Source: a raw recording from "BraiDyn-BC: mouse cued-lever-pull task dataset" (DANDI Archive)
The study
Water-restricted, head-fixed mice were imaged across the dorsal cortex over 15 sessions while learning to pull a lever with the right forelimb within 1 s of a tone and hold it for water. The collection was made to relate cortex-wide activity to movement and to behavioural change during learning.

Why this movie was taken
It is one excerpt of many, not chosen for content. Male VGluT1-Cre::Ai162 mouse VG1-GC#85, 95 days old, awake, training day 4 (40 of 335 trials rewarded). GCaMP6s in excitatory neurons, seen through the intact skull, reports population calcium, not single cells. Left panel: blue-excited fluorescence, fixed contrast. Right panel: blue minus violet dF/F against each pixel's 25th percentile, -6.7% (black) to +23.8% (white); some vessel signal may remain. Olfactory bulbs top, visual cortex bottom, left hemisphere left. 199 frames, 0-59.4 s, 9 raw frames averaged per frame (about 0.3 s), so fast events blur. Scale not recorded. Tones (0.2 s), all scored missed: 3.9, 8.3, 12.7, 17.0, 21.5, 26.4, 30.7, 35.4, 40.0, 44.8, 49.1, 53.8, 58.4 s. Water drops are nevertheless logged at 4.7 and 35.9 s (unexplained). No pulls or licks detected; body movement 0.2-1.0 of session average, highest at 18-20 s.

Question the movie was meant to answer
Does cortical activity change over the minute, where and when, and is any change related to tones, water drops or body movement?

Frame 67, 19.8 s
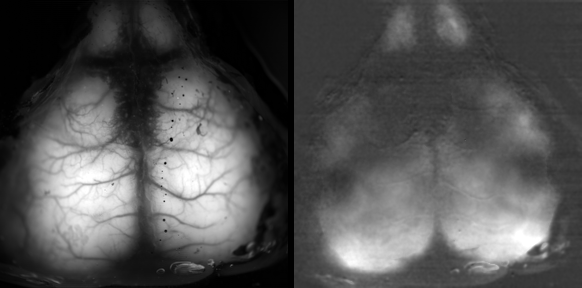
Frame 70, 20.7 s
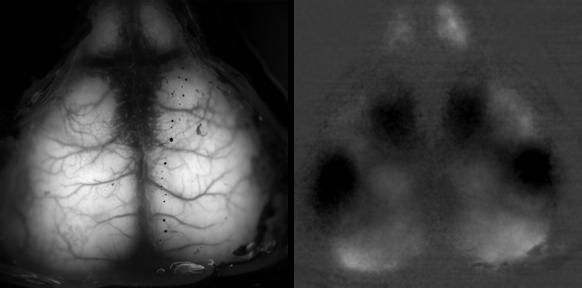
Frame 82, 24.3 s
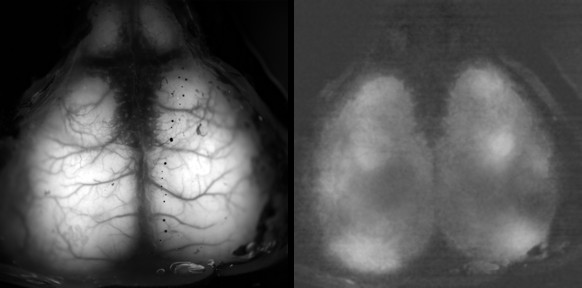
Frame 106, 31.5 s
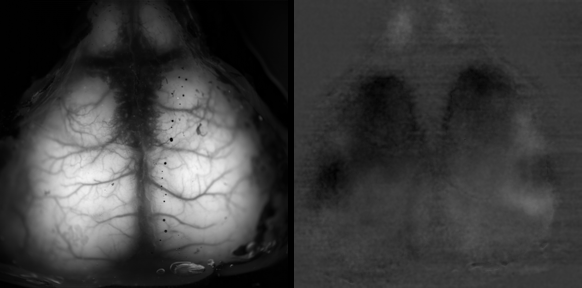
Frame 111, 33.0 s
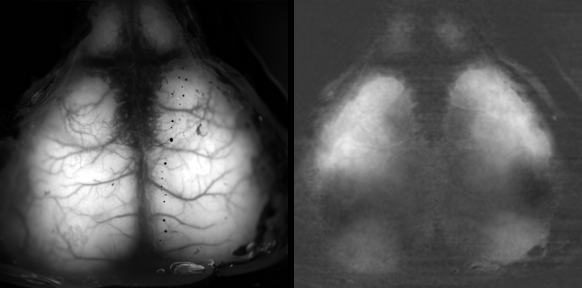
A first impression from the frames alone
Deep bilateral frontal silence about 1 s after a run of missed tones. Seen: M2 and anterolateral cortex are far below reference at 31.5-32.1, 36.3, 41.1, 45.6 and 50.1-50.4 s, each about 0.8-1.4 s after a tone (30.7 to 49.1 s). Anterolateral cortex alone is low at 16.8 s, before the 17.0 s tone. Posterior or central foci often stay at or above reference, so this is not whole-cortex dimming. Earlier analysis: M2 averages -0.8% at 1.2 s after tones against about +4% overall, mostly in raised-movement bins, but about 16% of shifted alignments give an equally large departure at some delay. Inference: a missed cue may evoke a brief stopping, startle or postural response that withdraws excitation from frontal cortex. Lows at 34.5 and 44.1 s had no recent tone, and tones at 53.8 and 58.4 s had no dip, so a coincidence between tone spacing and intrinsic cycling remains possible.

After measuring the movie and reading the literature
Frontal cortex dips, unclear link to tones
In one mouse ignoring its cue tones, signal at the front of the cortex dipped about one second after five tones in a row (four of the five clear without the blood-flow correction), but such dips also came without tones, and 19 missed tones in four other recordings showed no average dip.

First, what is missing: the deciding test, this session's other missed trials at full frame rate with video, could not be run, and the replication that could be run came out against a general effect. Across 19 missed tones in four other recordings M2 shows no average dip (z +0.04, p=0.61); six misses without licking or pulling give z +0.33 (p=0.82). No other movie matches this long still run, so a conditional effect is not excluded.

The lows are mostly real. M2 in both hemispheres falls to between -5.0 and -6.7% at 31.8, 36.3, 41.1, 45.6 and 50.4 s, 0.8-1.3 s after five consecutive tones. Lateral somatosensory cortex usually falls too, and visual or central cortex stays at or above reference in four of five. Four of five are strong in blue fluorescence alone, at -5 to -8.5%. The fifth, 50.4 s, is only -0.8% there and may be made by the violet subtraction. 'Silence' is not shown: values are relative to this minute's 25th percentile, and blood flow cannot be fully excluded.

The tone link is weak. Four of ten lows below -3% have no recent tone, and the 20.4 s map matches the post-tone maps at r 0.43-0.84, although two brief tone-free lows do not match. The other eight tones show no effect (p=0.17). Results depend on the null: jittering each tone gives p=0.008 with the delay free, but shifting the whole near-regular train, which keeps its spacing and the animal's slow state, gives p=0.27. The block and delay were chosen after they were seen. Lows occur in all five other movies (43), and 1 falls 0.55-1.55 s after a tone, or 4 if widened to 1.8 s, near chance. The measure works: it finds a rise at 44 pulls.

Movement may be involved. Here M2 is lower in bins with more movement (rho -0.61), but the sign reverses in three of five other movies, including both of the same mouse. Two-second bins cannot order tone, movement and dip. Stopping, startle and posture are untested.

I favour recurring, state-related frontal lows that fell in step with five tones (about 72%), with a conditional tone effect at about 18%. The source paper describes lever-pull-aligned activity, not missed-tone lows, in the passages read. The nearest known result is cue-related suppression of orofacial cortex in trained mice (PMC8285666); a bilateral M2 fall after an ignored tone would be new, but it is not established here.

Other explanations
1. Tone-evoked frontal decrease, conditional on state (about 18%). For: five of five late tones, jitter p=0.008, tone-window coefficient -3.2% beside the coarse movement covariate (jitter p=0.002, circular p=0.057). Against: other 8 tones, 19 misses elsewhere, six quiet misses elsewhere, tone-free lows, delay and block chosen after looking.
2. Small uninstructed movement or arousal change, with or without tone triggering; overlaps both explanations. For: rho -0.61 here; sounds can evoke small movements and pupil changes (PMC9905016). Against: sign opposite in 3 of 5 other movies (+0.57 to +0.65, including both of the same mouse), near zero in 2. Sensor is in 2 s bins; stopping, startle and posture are untested.
3. Undershoot after a peak: possible for 31.8, 34.5 and 41.1 s; unlikely for 36.3 and 45.6 s, where M2 had reached only 3.2 and 2.2%.
4. Artefact (about 10% for the set). Projection: none, wide-field. Averaging 9 frames blurs but cannot create lows of several frames. Excerpting sets the 25th-percentile reference, so 'below reference' is relative to this minute and 'silence' is not shown. Subtraction could have made the 50.4 s low; it is not the source of the other four. Blue alone still contains blood-flow signal, and the violet channel was not available alone. Dimming is excluded by the bright olfactory bulb and usually posterior cortex.
5. Water drop: 36.3 s is 0.4 s after a drop, but M2 is +8.7% at 5.1 s after the 4.7 s drop; 1 of 2, not general.

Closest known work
Nearest opened: PMC8285666 (passages). Wide-field imaging shows transient suppression of orofacial sensorimotor cortex after a whisker cue in trained hit trials; after the auditory cue, suppression is stronger in correct rejections than misses. Same: bounded cortical decrease after a cue. Differs: tongue-jaw cortex, faster, learned withholding, weaker in misses. Left as new if real: a bilateral M2 decrease about 1 s after an ignored tone.
PMC9905016 (opened, passages): sounds evoke small movements that explain sound-evoked visual cortex activity. Differs: activation, V1 and hippocampus.
PMC10120783 (opened, passages): activity falls below rest on stopping motorized walking. Differs: locomotion, mostly peripheral nodes.
PMC7332290 (opened, passages): cue and lick task; cortical signals correlate with outcome-dependent movements. No M2 dip in the passages read.
PMC13738511 (opened, abstract only): phase of a spontaneous rotational mode at cue arrival predicts a pull. Related to intrinsic cycling; no post-miss dip stated.
PMC7758730, PMC7142160 (not opened; search abstracts): global state tracks engagement; association areas suppressed early in trials after an auditory start cue.

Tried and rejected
Periodicity: autocorrelation at 4.5 s 0.11, spectral power spread over 2.3-5 s; no clean intrinsic cycle, which also weakens a simple rhythm explanation. Movement lead or lag: only lag 0 gives rho -0.61, others -0.03 to -0.20. Olfactory bulb against M2: r -0.31 here, -0.27 in rec_16130732, -0.08 to +0.26 in the other three; no general opposition. Run counting: 6 of 13 tones followed by M2 below -4%, longest run 5; circular p 0.11-0.14, shuffle p 0.09-0.13, not unusual with free delay. Narrow post-tone window for lows elsewhere: the shortfall (1 against 4.6) weakens to 4 against 5.7 when widened to 1.8 s, so I do not claim avoidance. My first draft said all five lows showed in blue alone; measurement gave four.

